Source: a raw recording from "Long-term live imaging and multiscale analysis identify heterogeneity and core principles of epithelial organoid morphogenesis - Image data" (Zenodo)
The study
The authors seeded patient-derived human cholangiocarcinoma (bile duct cancer) organoids and adult mouse pancreas organoids as cell clusters in matrix gel inside FEP-foil cuvettes, and filmed them for up to seven days with temperature and CO2 control. They measured behaviour at the level of cells, single organoids and whole cultures. No treatments were compared.

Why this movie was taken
It is one of many regions and time windows cropped from larger recordings to document how individual organoids behave. This one is an untreated human cholangiocarcinoma culture. Magenta is H2B-eGFP (nuclei, chromatin); green is LifeAct-mCherry (F-actin); overlap looks white. Zeiss Lightsheet Z.1, 20x/1.0. Each frame is a maximum-intensity z-projection, so near and far walls and neighbouring objects overlap and depth is lost. 144 frames, 30 min apart (interval from the paper), 0 to 71.5 h from the first frame; time since seeding is unknown. 0.33 µm per pixel, field about 170 µm wide. Medium was exchanged about every 48 h, at unknown times. No drift correction; abrupt whole-field shifts at 18.5, 47 and 68.5 h are inferred to be sample-holder movement.

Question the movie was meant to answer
How do the organoid's size, shape, position and cell arrangement change over time, if at all?

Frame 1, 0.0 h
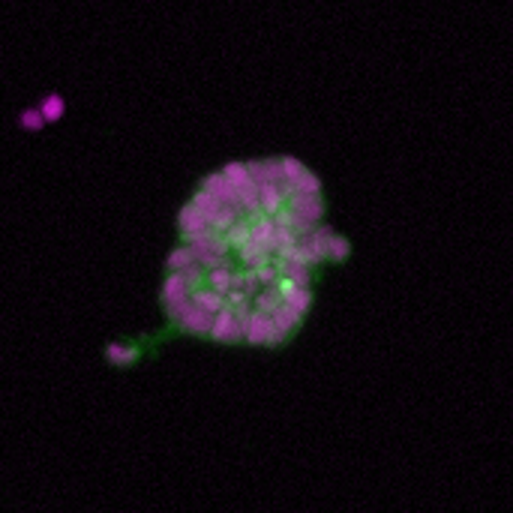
This organoid is a small epithelium of bile duct cancer cells growing in matrix gel. Cholangiocytes normally line ducts, with basal sides on matrix and apical sides, rich in cortical actin, facing a lumen. Cancer organoids often keep part of this polarity, and their size and shape depend on division, death, lumen fluid and actomyosin tension, along with how cells grip the matrix and each other. H2B-eGFP reports nuclei and chromatin, and LifeAct-mCherry reports F-actin. With no treatment, the movie asks how this culture remodels itself over three days.

At the start the organoid is a compact body of roughly 55 by 60 µm, with a slight waist that divides it into two lobes. This could reflect two fused clusters or one folding epithelium. Nuclei crowd the rim while F-actin is concentrated inside, which suggests apical surfaces facing inward; the darker gaps in one lobe may be small lumens, but the projection cannot confirm an open cavity. A few cells protrude as a bud from one flank, and on the opposite side an actin-rich strand reaches a cell about 20 µm away, probably migrating or tethered. The intense actin spot may be a contracting or dying cell. Two detached nuclei lack detectable LifeAct, so they are possibly dead cells.

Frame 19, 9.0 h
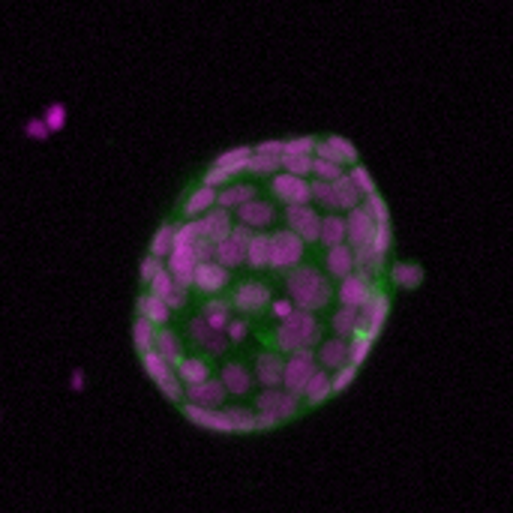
The organoid has turned from a compact two-lobed cluster into a thin-walled cyst, most likely by pumping fluid into a lumen. In the first 3 h it rounds up without growing: the waist disappears and most of the bud merges into the wall, consistent with cortical tension. It then expands, fastest after 4.5 h, to about 85 by 100 µm, roughly fourfold in volume if its depth scaled similarly. Nuclei spread apart and flatten along the rim, so stretching of existing cells explains this better than division. Cholangiocytes elsewhere secrete chloride and bicarbonate, drawing water in by osmosis; that is probably the driver here.

The actin strand retracts early, and the outlying cell loses LifeAct and shrinks to a small nuclear remnant, so it probably died rather than migrated. Small, bright nuclei within the outline may be dead cells in the lumen. The actin spot travels outward with the wall and persists, arguing against a brief contraction. One rounded cell remains on the bud's flank.

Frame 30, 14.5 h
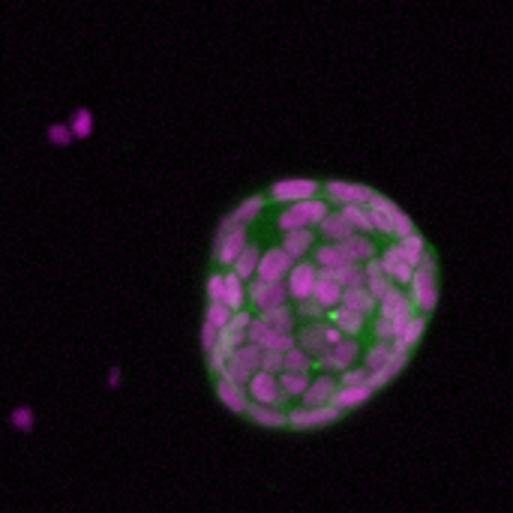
The cyst is now deflating in steps, probably because fluid leaves the lumen faster than the epithelium secretes it. It peaks at 9.5 h, narrows until 11 h, holds until about 13 h, and then shrinks again, most quickly in the last half hour. By 14.5 h it measures 78 by 83 µm instead of 85 by 100 µm, nearly a third less volume if depth followed. The wall stays smooth, so no rupture is visible; a small leak between cells, reduced secretion or actomyosin contraction could each explain this. One flank recoils about 12 µm while the opposite flank creeps about 9 µm farther from the detached nuclei, so the body shifts as it shrinks. Uneven grip on the gel may be the reason.

The epithelium also seems to roll. A cluster of nuclei near one flank moves about 25 µm toward the middle, while the bright actin spot moves about as far inward from the opposite rim. Nuclei at one end hold their places. Such opposite motion is expected when the near and far walls turn together, so the wall is probably carrying the spot, although cell rearrangement cannot be excluded. Turning of an uneven cyst may also add to the first narrowing. The rounded cell on the bud's flank dwindles to a LifeAct-positive nub and is lost from the outline by 13.5 h; whether it was reabsorbed or died is unclear.

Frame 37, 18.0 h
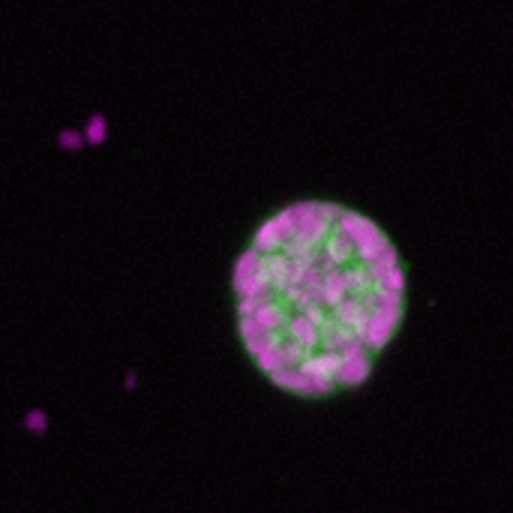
The deflation becomes a rapid collapse, and the thin-walled cyst turns into a compact, thick-walled body. From 14.5 to 16.5 h the organoid shrinks from about 78 by 83 µm to 51 by 63 µm, losing over 60% of its volume if depth followed, and then stays compact until 17.5 h. Fluid loss through a breach or loosened junctions, helped by wall recoil, is the likeliest cause; no opening is visible.

As the lumen shrinks, the cells probably become taller: nuclei crowd the rim, and by 16.5 h F-actin forms radial streaks, as expected of lateral cortices converging on a nearly closed lumen. Folded wall could contribute, since a cleft indents one flank at 16.0 h. A compact, bright nucleus beside it could be mitotic or dying.

By 18.0 h the organoid widens to about 56 µm, and the radial F-actin weakens as nuclei spread across the middle. This suggests resealing and early refilling. An actin-rich nub stays on one flank, perhaps a matrix attachment.

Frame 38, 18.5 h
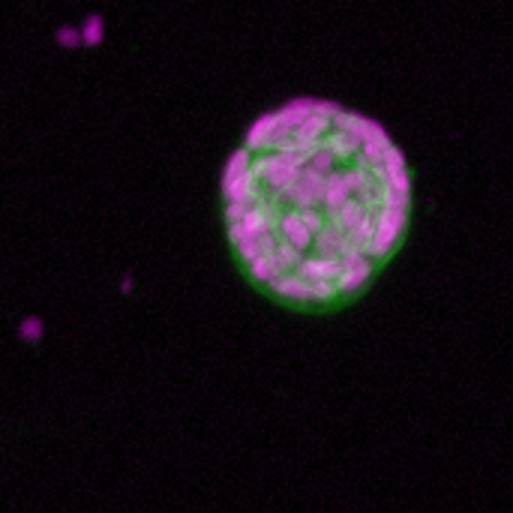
The epithelium is refilling its lumen, so the collapse has reversed. Judged by nuclei alone, the organoid grows in half an hour from about 57 by 64 µm to 62 by 67 µm, roughly a quarter more volume if depth followed. Rim nuclei look thinner and more aligned with the surface, while those over the middle stand further apart, as expected when existing cells stretch around accumulating fluid. On both flanks, LifeAct now forms partial arcs inside the nuclear rim, probably apical cortices around a reopening lumen. This supports the earlier reading of resealing and renewed secretion, although no seal is directly visible.

The whole field, including the detached nuclei, moves about 33 µm together, so the organoid did not migrate. The thick LifeAct crescent on one side, with loss of the rim opposite, is probably channel misregistration during that movement, not actin polarization. The actin-rich nub persists on its flank.

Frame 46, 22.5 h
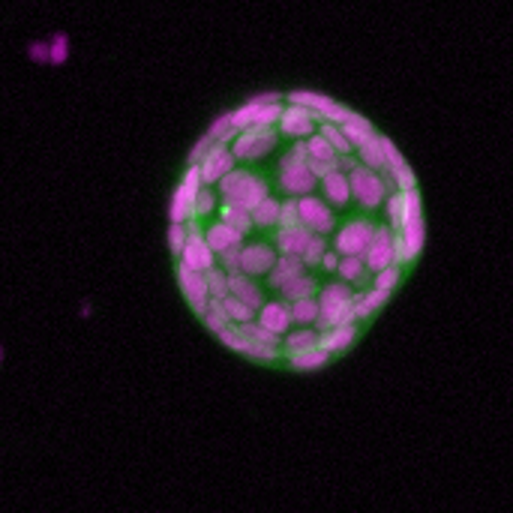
The epithelium keeps refilling its lumen and returns almost to its first peak, growing from about 62 by 67 µm to 84 by 92 µm, roughly 2.5-fold in volume if depth followed. Expansion is quickest at the start and then slows, perhaps because wall tension increasingly opposes osmotic inflow. Rim nuclei flatten and those over the middle separate into a sparse single-layer pattern, so stretching again explains most of the growth. Sustained inflation supports a resealed barrier; LifeAct arcs inside the rim thin with the wall.

After allowing for whole-field drift, the detached nuclei move a few micrometres away from the organoid, probably because it pushes the surrounding gel outward. The lopsided LifeAct crescent largely evens out, supporting misregistration, although one flank stays flattened.

A bright actin spot reappears by 19.0 h and persists; whether it is the earlier one is unclear. The flank nub is no longer distinct by 22.5 h, perhaps absorbed or stretched flat.

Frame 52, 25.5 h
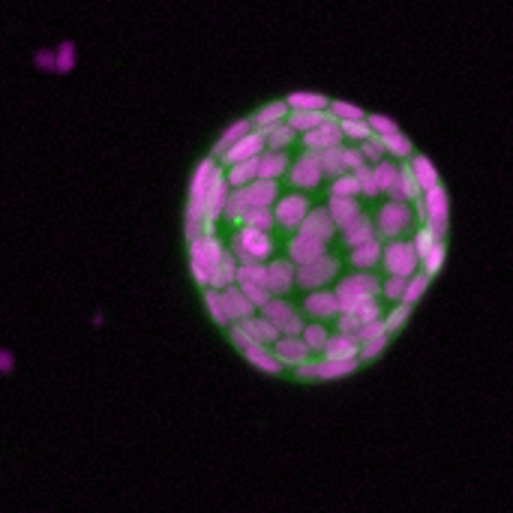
The cyst is reaching a new plateau, with fluid inflow probably nearing balance with leakage and wall tension. It grows from about 84 by 92 µm to 87 by 96 µm, nearly all by 24.5 h, and then holds. LifeAct arcs run just inside the flattened rim nuclei, consistent with an apical cortex facing a sealed lumen. One flank stays straight, perhaps held by stiffer matrix or an unseen neighbour.

Some cells are probably dividing while stretched. At 25.5 h one nucleus becomes a bright chromatin ring with a dim centre, as expected of a prometaphase or metaphase plate seen end-on; half an hour earlier the nuclei there were large and diffuse. Another bright, clumped nucleus at 25.0 h may also be mitotic, but I cannot trace daughters. Division would add cells to a sheet so far enlarged mainly by stretching.

The actin spot keeps its place among neighbouring nuclei, suggesting wall attachment. A small, round nuclear body, possibly apoptotic, is lost from view after 24.0 h.

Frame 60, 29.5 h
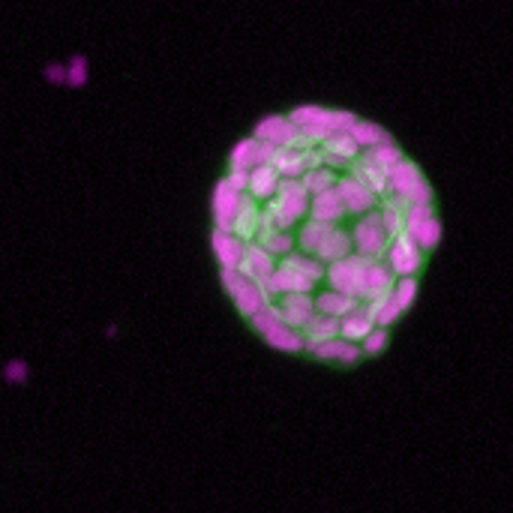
The cyst is starting a second deflation, most likely because its lumen is again leaking faster than the epithelium fills it. It holds its plateau until 27.5 h, then shrinks from about 87 by 96 µm to 76 by 88 µm, losing about a third of its volume if depth followed. Rim nuclei become rounder and scallop the surface. The apical LifeAct arcs retreat inward and turn wavy by 29.5 h, as expected when the wall thickens by recoil and the apical side buckles around less fluid.

The chromatin ring seen at 25.5 h splits into two parallel bars by 26.0 h, confirming mitosis. A second ring at 27.5 h becomes compact bright chromatin at 28.0 h, possibly another division. At 28.5 h the basal surface bulges over bright, clumped chromatin near one end of the cyst, and by 29.0 h two compact masses lie about 11 µm apart there, as expected of a late anaphase with the daughters pulled along the wall. In cultured kidney epithelium small leaks open beside dividing cells, especially in telophase (PMC11744050). Divisions might contribute here, but shrinkage began before this bulge appeared, so it did not start the leak.

From 29.0 h a cell bulges from another flank; whether it is extruding, or marks a breach, is unclear.

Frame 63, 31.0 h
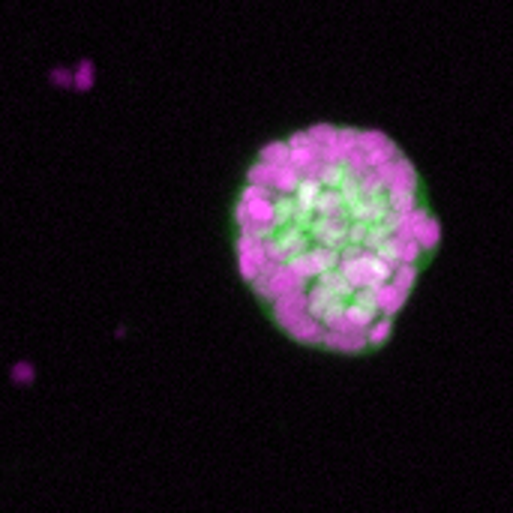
The second deflation continues: the lumen keeps losing fluid and the wall thickens as it recoils. The organoid shrinks from about 76 by 88 µm to 70 by 77 µm, more than a quarter of its volume if depth followed, with the loss slowing in the last half hour. Nuclei pack several deep along the rim. The apical LifeAct arcs crumple and by 31.0 h form a dense mesh over the middle, probably crowded apical and lateral cortices around a narrowed lumen. A band of nuclei separates a smaller LifeAct patch from the main one, perhaps a fold or lumen pocket.

Division continues during shrinkage: a rim nucleus becomes a bright chromatin bar at 30.5 h, as expected of a metaphase plate seen side-on, and is still compact at 31.0 h.

The bulging cell has not detached. Neighbouring nuclei recede, leaving LifeAct-positive, nucleus-free margins beside it, which favours a matrix attachment over extrusion. No breach is visible.

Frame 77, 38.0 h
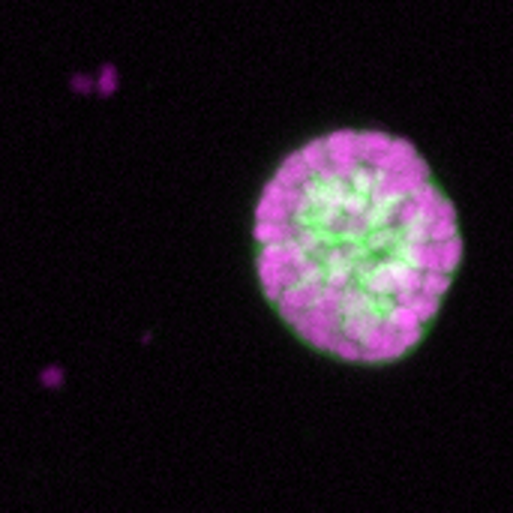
The second deflation bottoms out at about 31.5 h, and the epithelium then reorganises while it enlarges slowly rather than refilling quickly as it did after the first collapse. It goes from about 66 by 76 µm to 68 by 79 µm, nearly a fifth more volume if depth followed. Secretion may only just exceed leakage, or added cell mass and crowded, taller cells may account for much of it.

Between 32.0 and 33.5 h the separate LifeAct patch joins the main mesh, and by 37.0 h F-actin forms radial streaks and branches converging on the centre. Nuclei form a smoother, thick rim, suggesting tall wedge-shaped cells with basal nuclei and apical sides meeting around a narrow or folded lumen. The bulging cell is level with its neighbours by 32.0 h, so it was not extruded.

Division continues: a chromatin ring appears near the former bulge at 32.0 h, paired bars resembling anaphase on the opposite flank at 34.5 h, and several condensed bars at 35.5 h. New cells are therefore probably packing into the wall. Whole-field drift accounts for most of the organoid's displacement.

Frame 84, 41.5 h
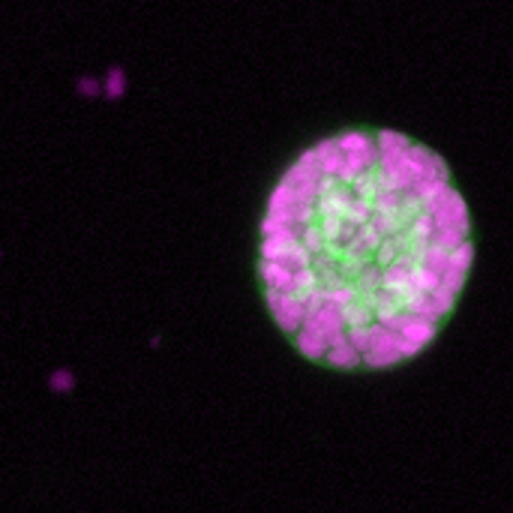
The epithelium is still proliferating and rearranging while it enlarges slowly, from about 68 by 79 µm to 71 by 81 µm. That is about a tenth more volume if depth followed, far slower than the first refilling. Added cell mass or a little luminal fluid could explain it.

From 40.0 h the radial LifeAct streaks gradually give way to a finer mesh, and by 41.5 h it encloses more individual nuclei over the middle. The tall cells are probably relaxing or shuffling so that more are seen end-on; the coarse streaks also weakened before the first refilling, but no open lumen is evident yet. The contour becomes smoother, with a thin LifeAct edge outside the nuclei that is probably basal cortex.

Two divisions stand out: paired chromatin bars at 39.0 h and another pair on the opposite side of the actin mesh at 40.5 h, each resembling anaphase beside concentrated F-actin. Both project inside the nuclear rim, as apical mitoses would, although cells on the near or far wall could look the same. The organoid's small displacement matches the detached nuclei, so it is drift.

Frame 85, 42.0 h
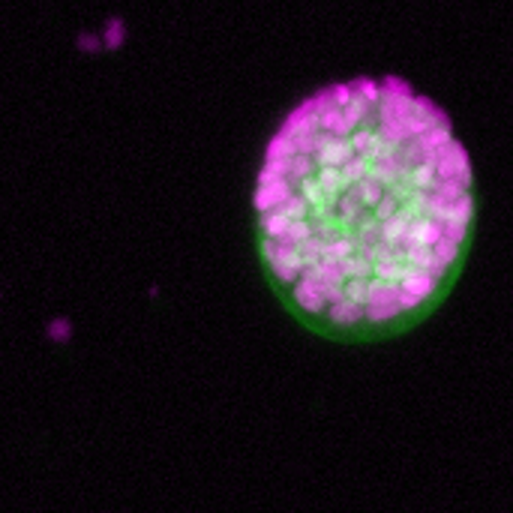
The epithelium keeps proliferating and may be starting to refill its lumen, but half an hour is too short to be sure. The nuclear outline widens from about 71 by 81 µm to 73 by 83 µm, about 7% more volume if depth followed. That is faster than over the preceding hours, so fluid entry is a possible cause, although the sample also moved and may have altered the outline.

One division is likely: a bright nuclear body at the rim is replaced by two compact chromatin masses about 9 µm apart, centred on the same site, as expected of late anaphase. They lie side by side along the surface, so both daughters would probably stay in the wall.

The detached nuclei move about 16 µm with the organoid, so this is not migration. LifeAct moves only about two-thirds as far, so its thick basal crescent and altered overlap with central nuclei are best read as channel misregistration, not actin polarization.

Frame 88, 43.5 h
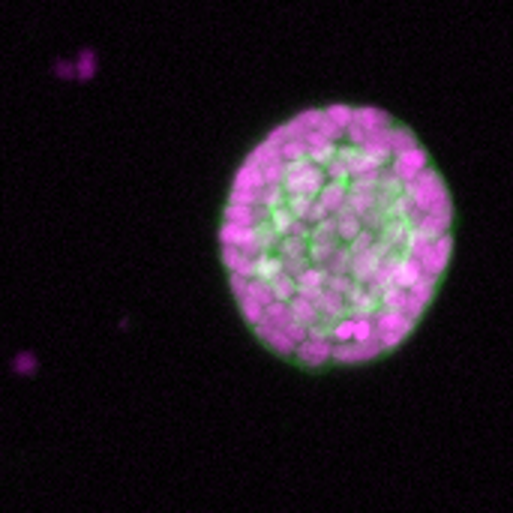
The epithelium is now refilling its lumen for a second time, which strengthens the tentative reading at 42.0 h. The nuclear outline grows steadily from about 72 by 82 µm to 77 by 86 µm, roughly a fifth more volume if depth followed. Added cell mass alone is unlikely to act this fast, so renewed fluid secretion behind a tighter barrier is probable. The central LifeAct mesh opens into partial arcs inside the nuclear rim, first clear on one flank and then on both. Individual nuclei stand out between them, as expected of apical cortices separating and wall cells seen face-on. The rim remains thick, so the lumen is probably still small.

Division continues: two compact chromatin masses about 6 µm apart appear in the basal part of the outline at 43.5 h, resembling anaphase.

The LifeAct crescent largely disappears by 42.5 h, supporting misregistration. The organoid's displacement largely matches that of the detached nuclei, so it is drift.

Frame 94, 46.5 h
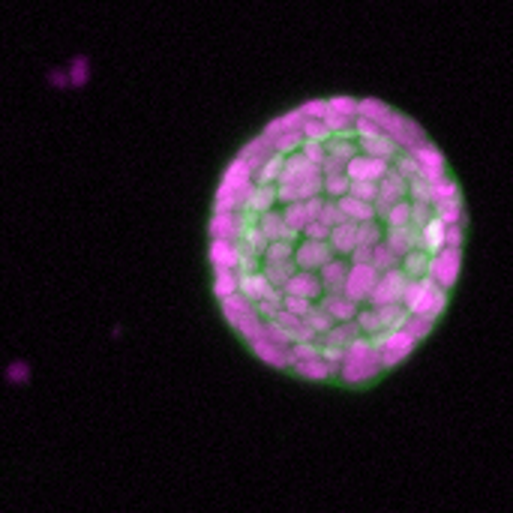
The epithelium is inflating one central lumen, and fluid entry explains this growth better than new tissue. The nuclear outline grows from about 77 by 86 µm to 83 by 94 µm, over a quarter more volume if depth followed, slowly until 44.5 h and faster afterwards. The lumen boundary marked by LifeAct expands much more, while the flank wall thins from roughly 17 to 11 µm. Wall volume therefore changes little, as expected when existing cells shorten and spread around fluid.

The apical LifeAct arcs join into an angular outline by 45.0 h and a nearly continuous, smooth ring by 46.5 h, so pressure is probably smoothing the buckled apical side. A LifeAct-rich patch over the middle fades meanwhile, perhaps a fold being stretched out. Nuclei there separate, with F-actin visible between them.

The paired chromatin masses are indistinct by 44.0 h, consistent with decondensing daughters. At 46.5 h a compact, bright nucleus appears on the apical ring, possibly an apical mitosis or a dying cell.

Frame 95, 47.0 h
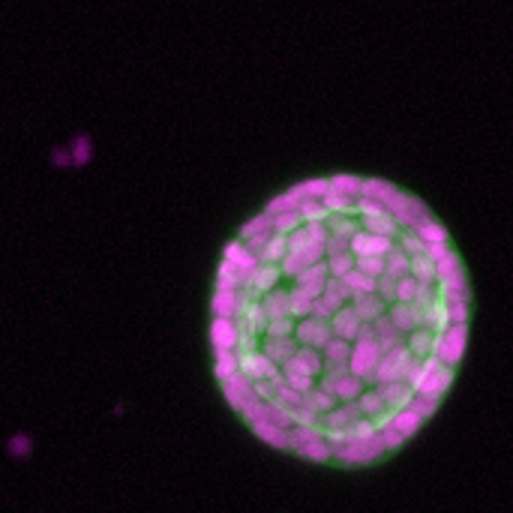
The epithelium is still filling its lumen, but only slightly over this half hour. The nuclear outline goes from about 83 by 94 µm to 85 by 95 µm, a few percent more volume if depth followed. The apical LifeAct ring also widens slightly and stays closed, as expected of a sealed, pressurised lumen. The basal contour loses much of its angular corner, consistent with wall tension evening out.

The detached nuclei and the organoid move about 25 µm together, so this is sample movement, not migration. The disturbance caused no visible deflation.

The compact, bright nucleus on the apical ring at 46.5 h is no longer distinct, leaving concentrated LifeAct and a paler nucleus there. It may have divided or moved, but no daughters can be traced. On the opposite flank, a rim nucleus becomes a bright bar crossing the wall, possibly a metaphase plate seen side-on. If so, its spindle would lie along the wall and keep both daughters in the epithelium.

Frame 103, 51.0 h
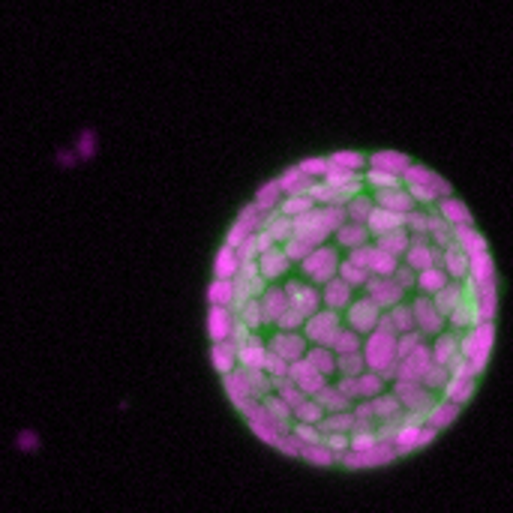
The epithelium keeps pumping its lumen up and passes both earlier peaks, probably because divisions have added cells and a sealed wall can now enclose more fluid. The nuclear outline grows steadily from about 85 by 95 µm to 95 by 105 µm, roughly a third more volume if depth followed, with no plateau yet. The apical LifeAct ring moves outward with it and the wall thins. Rim nuclei approach a single flattened row, and those over the middle separate with wider F-actin between them, so stretching still accounts for most of this growth.

On one flank, apical LifeAct broadens from a line into a wedge, with a faint actin nub on the basal side. A fold or locally contractile cells held by matrix could explain this. A small LifeAct spot brightens among clustered nuclei, possibly where several apical cortices meet, although a midbody is also possible.

The bar-like rim nucleus of 47.0 h is soon indistinct, so its division remains unproven. A bright, compact nucleus at 47.5 h, gone by 48.5 h, may be another mitosis.

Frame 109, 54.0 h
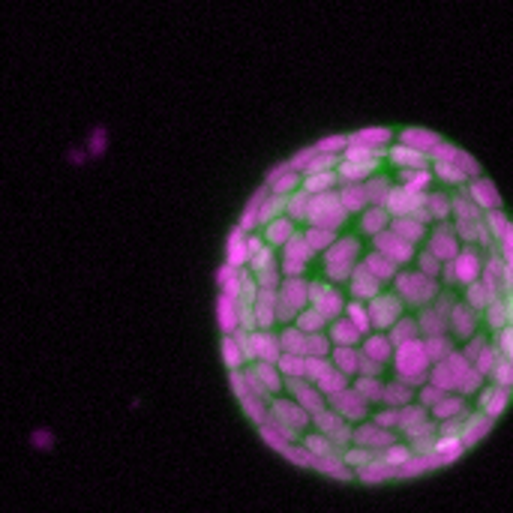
The epithelium is still inflating, with no plateau, as its cells continue to flatten around a growing lumen. Its visible long axis lengthens steadily from about 105 to 117 µm, which would mean nearly 40% more volume if the other axes kept pace. One flank leaves the field after 52.0 h, so its full width is now unknown. Rim nuclei become longer and flatter, and the apical LifeAct ring moves close beneath them and loses contrast, as expected of a thinning wall. The flank's LifeAct wedge weakens before it is partly cropped, which favours a fold being pulled flat over lasting local contraction.

Cells keep dividing under this stretch. A bright chromatin bar, probably a metaphase plate seen side-on, appears near the cropped flank at 51.5 h and is gone by 52.0 h; two more appear among the wall nuclei at 54.0 h. By contrast, one bright round nucleus persists for all 3 h, so it is unlikely to be an ordinary metaphase. The LifeAct spot shrinks but remains, making a midbody less likely. The detached nuclei drift about 4–5 µm toward the organoid's cropped side.

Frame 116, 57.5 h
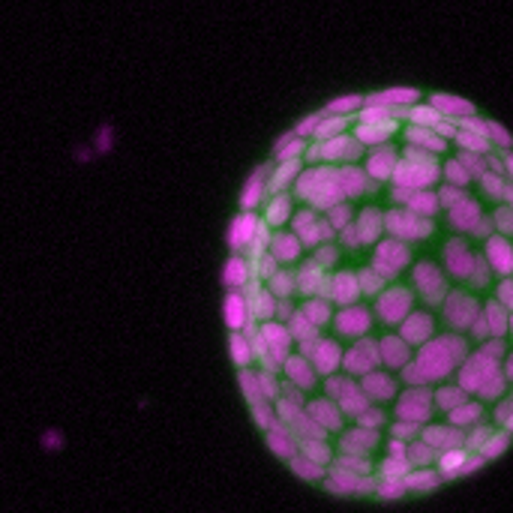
The epithelium keeps inflating without a plateau, which points to sustained secretion behind a sealed barrier. Its long axis grows steadily from about 117 to 135 µm, implying roughly half more volume if the other axes kept pace, although one flank is still cropped. One pole advances nearly three times as far as the other, about 13 against 5 µm, while the detached nuclei barely move along that axis, so the wall or gel probably yields unequally. Nuclei over the middle separate further, with wider F-actin areas between them.

The exposed flank flattens instead: its rim nuclei are rounder and bulge outward, over a straight apical LifeAct line. Stiffer matrix or local actomyosin tension could resist the pressure there.

The two chromatin bars of 54.0 h each give way to paired, paler bodies by 54.5 h, supporting mitosis. Another bright pair appears at 57.0 h, resembling anaphase, and decondenses or moves from view by 57.5 h. The persistent bright nucleus becomes oval, again unlike metaphase. The LifeAct spot turns diffuse only at 57.5 h.

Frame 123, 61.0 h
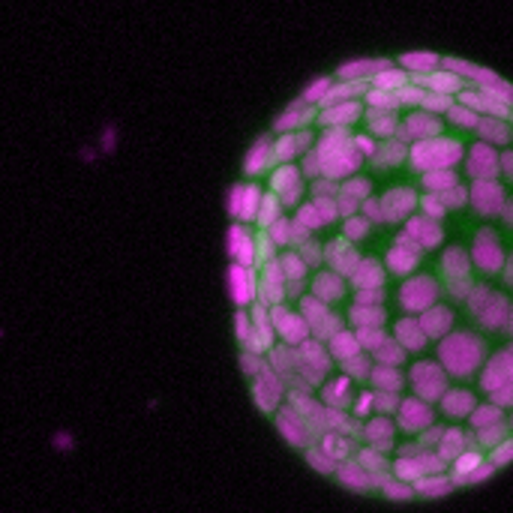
The epithelium keeps inflating behind a sealed wall, though more slowly than before. Its long axis grows steadily from about 135 to 147 µm, nearly 30% more volume if the other axes kept pace. One pole advances about 12 µm while the opposite pole and the detached nuclei hardly move along that axis, strengthening the case for unequal resistance from gel or wall. The exposed flank stays straight, with thick, overlapping rim nuclei, whereas those at the advancing pole are flat.

Division remains frequent and can add cells to the stretched sheet. A chromatin bar, probably a metaphase plate, crosses the advancing rim at 59.0 h. At 60.5 h, paired bars about 10 µm apart there resemble anaphase, separating along the wall so that both daughters would stay in the epithelium. Another anaphase-like pair appears among the wall nuclei at 61.0 h.

The LifeAct spot sharpens again by 58.0 h and persists, so its diffuse look at 57.5 h was only transient. The persistent bright nucleus also remains.

